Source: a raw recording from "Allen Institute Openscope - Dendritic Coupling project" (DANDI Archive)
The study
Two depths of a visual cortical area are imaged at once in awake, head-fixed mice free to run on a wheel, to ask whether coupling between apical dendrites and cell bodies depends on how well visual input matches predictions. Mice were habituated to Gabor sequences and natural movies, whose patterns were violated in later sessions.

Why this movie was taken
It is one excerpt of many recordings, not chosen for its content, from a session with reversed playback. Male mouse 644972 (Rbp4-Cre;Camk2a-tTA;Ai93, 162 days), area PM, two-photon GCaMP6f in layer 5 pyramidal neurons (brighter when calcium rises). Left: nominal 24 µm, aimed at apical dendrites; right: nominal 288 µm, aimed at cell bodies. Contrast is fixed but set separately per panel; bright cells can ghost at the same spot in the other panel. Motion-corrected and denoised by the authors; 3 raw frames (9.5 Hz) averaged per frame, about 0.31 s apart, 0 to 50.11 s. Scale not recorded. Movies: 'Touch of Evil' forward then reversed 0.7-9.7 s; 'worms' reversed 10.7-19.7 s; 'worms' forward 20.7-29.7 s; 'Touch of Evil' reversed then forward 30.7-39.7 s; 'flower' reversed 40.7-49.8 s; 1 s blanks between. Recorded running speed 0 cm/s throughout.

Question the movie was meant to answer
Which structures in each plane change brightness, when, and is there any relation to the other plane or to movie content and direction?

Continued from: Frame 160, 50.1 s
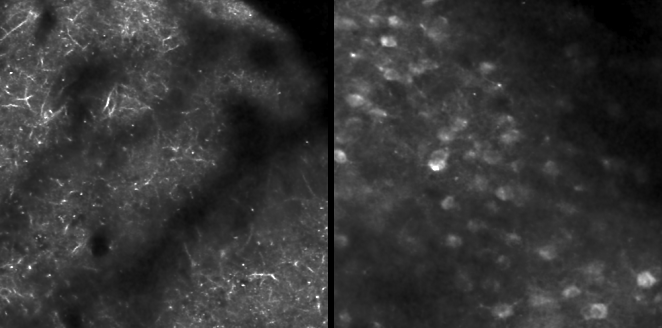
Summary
Layer 5 pyramidal neurons integrate input along apical dendrites that end in superficial tufts. In other work, back-propagating and dendritic spikes link these tufts to the soma; in V1, almost all tuft events also appeared in proximal compartments, but tuft events were only about 60% as frequent as those of the soma, probably because low-frequency spikes fade on the way up (PMC6974354). Here, GCaMP6f reports brief, staggered bursts in individual neurons rather than population volleys. Firing began before any clip of the excerpt (0.3 s). A soma below the main cluster burst at 6.0 s as offset tuft segments lit, but an upper soma saturated at 12.6 s with little tuft response. Long branches and an edge soma rose together at 14.2–14.5 s. The isolated neuron burst at 14.8–15.1 s and again at 38.1 s, and the same shallow structures flared both times. A deep punctum and two shallow segments flashed together at 10.7, 12.3, 19.9 and 38.1 s, and weakly at 25.8 s. Several somata fired soon after forward "worms" began (21.1–21.4 s), two of them already slightly raised beforehand; tuft segments matched a third. At 28.0 s tuft branches, a deep process and two dim somata began rising together. Further soma–tuft matches came at 40.0 s, during a blank, and at 43.2 and 49.8 s. Lulls at 27.1 and 47.3 s occurred while clips continued. Most bursts cleared within about a second.

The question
The movie answers partly. It shows clearly that somata, some with proximal dendrites, brighten in the deep plane, while groups of tuft branches and puncta brighten in the shallow plane. Many events coincide across planes (6.0, 14.5, 21.1, 38.1, 40.0, 43.2, 49.8 s), at offsets that argue against ghosting. Others do not: somatic bursts at 12.6, 16.7 and 23.3 s lack an obvious tuft partner, and tufts flash without a clear soma at 12.9 s. Two links repeat more often than chance alignment would give: the punctum with its two segments, and the isolated soma with its proposed tuft. Ownership is still unproven, and 0.31 s sampling rarely shows which compartment leads. Relation to content or direction is not established: activity occurs in both directions and in blanks, and the "worms" onset cluster is a single trial. In another mouse of this dataset, somata also brightened in staggered bursts during a blank screen, so such firing needs no movie.

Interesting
1. The isolated neuron's proposed tuft flared strongly with its soma at 14.8 and 38.1 s, weakly at 6.6 s, and stayed dark during the 16.7 s burst, which also saturated the display. Coupling may vary with spike frequency or dendritic inhibition, or another neuron may own the tuft. A neighbouring set of structures flashed without this soma at 18.3 and 41.6 s, so it probably belongs elsewhere. Confidence: moderate in the repetition, low in the cause. Test: trace or sparsely label the neuron, then record its soma electrically during tuft imaging.

2. Proposed tufts dimmed before their somata in the isolated neuron both times, and also at 6.0, 14.5, 21.7 and 43.5 s. This could reflect faster dendritic calcium clearance, or somatic spiking outlasting the dendritic event. Confidence: moderate in the order, low in the mechanism. Test: faster imaging of evoked bursts of known spike number.

3. The deep punctum and the two segments beside a vessel rose together five times, with and without a movie playing. They may be one apical trunk and its tuft, from a neuron whose soma lies below the imaged plane. Confidence: high in the shared timing, moderate in the anatomy. Test: a volume stack following the punctum up to the segments and down to its soma.

